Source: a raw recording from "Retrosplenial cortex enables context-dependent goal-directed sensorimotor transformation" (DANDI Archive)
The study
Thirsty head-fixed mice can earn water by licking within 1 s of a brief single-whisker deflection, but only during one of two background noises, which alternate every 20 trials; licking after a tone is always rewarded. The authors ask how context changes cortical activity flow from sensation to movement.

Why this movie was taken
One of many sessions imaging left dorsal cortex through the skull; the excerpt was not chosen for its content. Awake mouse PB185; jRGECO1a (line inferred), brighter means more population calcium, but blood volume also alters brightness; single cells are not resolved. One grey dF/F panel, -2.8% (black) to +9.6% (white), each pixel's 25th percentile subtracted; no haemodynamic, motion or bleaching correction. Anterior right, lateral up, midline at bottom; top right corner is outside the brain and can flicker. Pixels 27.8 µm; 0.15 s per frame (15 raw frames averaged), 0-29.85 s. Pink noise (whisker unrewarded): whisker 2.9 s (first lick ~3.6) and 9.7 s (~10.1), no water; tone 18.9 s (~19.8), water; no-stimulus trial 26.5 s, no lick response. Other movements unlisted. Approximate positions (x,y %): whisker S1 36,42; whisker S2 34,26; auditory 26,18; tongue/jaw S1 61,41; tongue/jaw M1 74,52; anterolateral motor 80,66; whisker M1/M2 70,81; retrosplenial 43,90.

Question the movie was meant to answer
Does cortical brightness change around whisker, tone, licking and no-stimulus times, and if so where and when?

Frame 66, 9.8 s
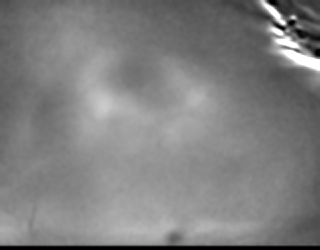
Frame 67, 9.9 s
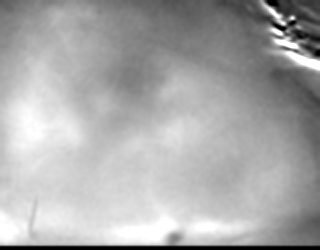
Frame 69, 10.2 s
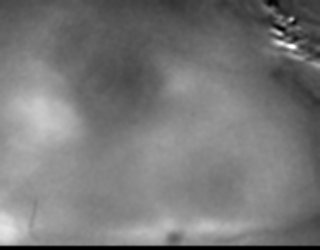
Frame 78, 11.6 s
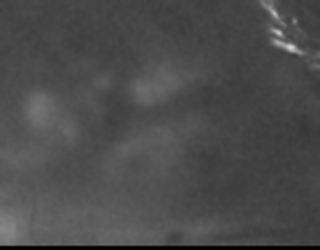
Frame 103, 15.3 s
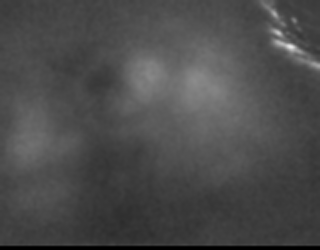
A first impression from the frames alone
A deep low appears to move from front to back over about 1.5 s. Seen: the main low covers frontal motor cortex at 12.8 s, lateral somatosensory cortex at 13.2-13.5 s and posterior cortex at 13.8-14.4 s, with the front recovering as the back falls. Established: slow waves in sleep often travel from front to back. Inference: this could be a travelling silent state in an awake, task-engaged mouse, not three unrelated local lows. Against this, a single sequence could arise by chance, and other lows appear to jump.

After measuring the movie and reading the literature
One front-to-back dimming sequence, travel unproven
Once in one awake mouse, the imaged cortex dimmed at the front, then the middle, then the back over about 1.5 seconds; the order is rarer than simple shuffling gives, but it moved in jumps and none of 8 other broad dimmings in four clips matched it at the main setting, so a single travelling silent wave is not shown.

What cannot be tested comes first: the unbinned frames, the rest of the session, and pupil, face or electrical recordings are not available here. Whether this was a sleep-like state, and what caused it, is untested.

One sequence, in one clip of one mouse, was examined. About two seconds after an unrewarded lick, frontal tongue/jaw and motor cortex dimmed at 12.75 s, somatosensory cortex at 13.2-13.35 s and posterior cortex at 13.8 s, with the front rebounding while the back was still low. A plane explains 83% of the timing, at about 6 mm/s. Falls are faster than in the calcium-insensitive clip once its light leak is excluded, so blood alone is an unlikely source, though nothing was corrected for it.

Four measurements speak against a single moving low. Posterior cortex was already dark at 12.45 s, before the front. The centre dimmed, brightened and dimmed again within three frames. All posterior pixels began their low in one 150 ms frame, whereas a synthetic low at the fitted speed spreads onsets evenly. Optical flow was steady for a synthetic blob but not for the real sequence. Averaging 15 raw frames could produce such steps from a fast wave, so they do not rule one out.

Two measurements speak against pure coincidence. When spatial components were shifted independently, an equally ordered front-to-back low appeared in 0-2% of surrogate clips at eight of nine settings, and in 10.7% at the loosest. Those figures take no account of the sequence having been picked by eye. Frontal signals also tended to lead central ones in this clip, even without the sequence, but did not lead posterior ones, and the calcium-insensitive clip shows a front-lead too.

It did not repeat. At the main setting 0 of 8 other broad lows matched, 7 of them in three other calcium clips; only the loosest setting gave matches, 2 of 12. Posterior lows came within 1.5 s after 9 of 19 frontal lows and before 10 of 19 (P=0.25). The same mouse in another session shows frontal then posterior lows with a bright middle.

The source passages read report trial averages and zero-lag correlations, not travelling lows. The nearest paper opened, PMC10015011, already describes mixed local and large waves in awake mouse cortex. What is left as new is one unreplicated example.

Verdict: the order is real and unusual, but travel is not shown. Separate regional lows with some local spread is my preferred reading (about 0.6); a travelling or chained decrease remains possible (about 0.3).

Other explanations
1. One front-to-back travelling or causally chained decrease (about 0.30). For: R2 0.83, front recovers while the back is low, rarity in surrogates, graded middle strip. Against: posterior-first low, jumps, unsteady flow, 0 of 8 other broad lows alike. A fast front (20-40 mm/s, the large-wave speed in PMC10015011) would cross in about three 150 ms bins or fewer, so one with unequal local dwell times is not excluded.
2. Sleep-like OFF state or microsleep: part of 1 or of the main reading; untested. The mouse licked at ~10.1 s and answered the tone at ~19.8 s, which does not exclude a brief one.
3. Blood-volume wave or post-lick undershoot (about 0.07). For: no correction applied; vessel-pattern correlation drifts 0.66 to -0.26 over f82-97, so a slow blood component may lie beneath; front-lead also in tdTomato. Against: 150 ms falls exceed those of the tdTomato clip, though that is a different mouse without licks in the clip.
4. Motion, focus or stray light (about 0.03). Against: local shapes with changing borders; the stray light in the tdTomato clip looks different. No motion registration was measured.

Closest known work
NEAREST: PMC10015011 (opened). Cortex-wide voltage imaging of awake mice: large waves at 20-40 mm/s, local patterns peaking near 3 mm/s, broader directions and more local sources, sinks and saddles than under anaesthesia, and some presumed sleepy phases. Same: awake, mixed local and large patterns. Differs: voltage phase fields, no task, no isolated lows. Left as new: only one unreplicated front-to-back ordered calcium low between task trials.
PMC9722264 (opened): spontaneous slow waves mostly anterior to posterior (60% of events first in S1). Differs: active-event onsets, slow-wave state, no task.
PMC8055070 (opened): anaesthetised delta waves mostly rostral to caudal, with reversals and disorder. Differs: anaesthesia, voltage.
PMC5401891 (opened): slow-wave motifs in both directions, back-to-front commoner towards waking. Differs: depolarising events, barbiturate.
PMC7758730 (opened): widefield calcium in tasks; 3-6 Hz fluctuations global and tied to engagement. Differs: no travelling lows in passages read.
PMC10991327 (opened): standing and travelling calcium waves in awake mice. Differs: recording-wide components.

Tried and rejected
Whole-clip optical flow in lows: no consistent direction (posteriorward 54, 58, 25, 48% of frames in four calcium clips). Front-posterior correlation: peak at zero lag (0.30) here, weak front-lead in rec_16214005. Frontal-posterior pairing: P=0.25. Vessel-pattern test is ambiguous: bright-tissue frames 22, 67 and 135 also give 0.62-0.65. tdTomato frames 20-52 were rejected because stray light sweeps the field. Laser movie: other frame interval, joined trials.

Could processing make it? Subtracting a fixed 25th percentile per pixel, and a fixed F0, cannot move a low, but sets each pixel's threshold. Averaging 15 raw frames could turn a fast front into the steps seen, so steps do not exclude one. The -2.8% floor hides true minima and blunts flow. Excerpting about 30 s of the session leaves direction statistics open; choosing the sequence by eye inflates its apparent order.

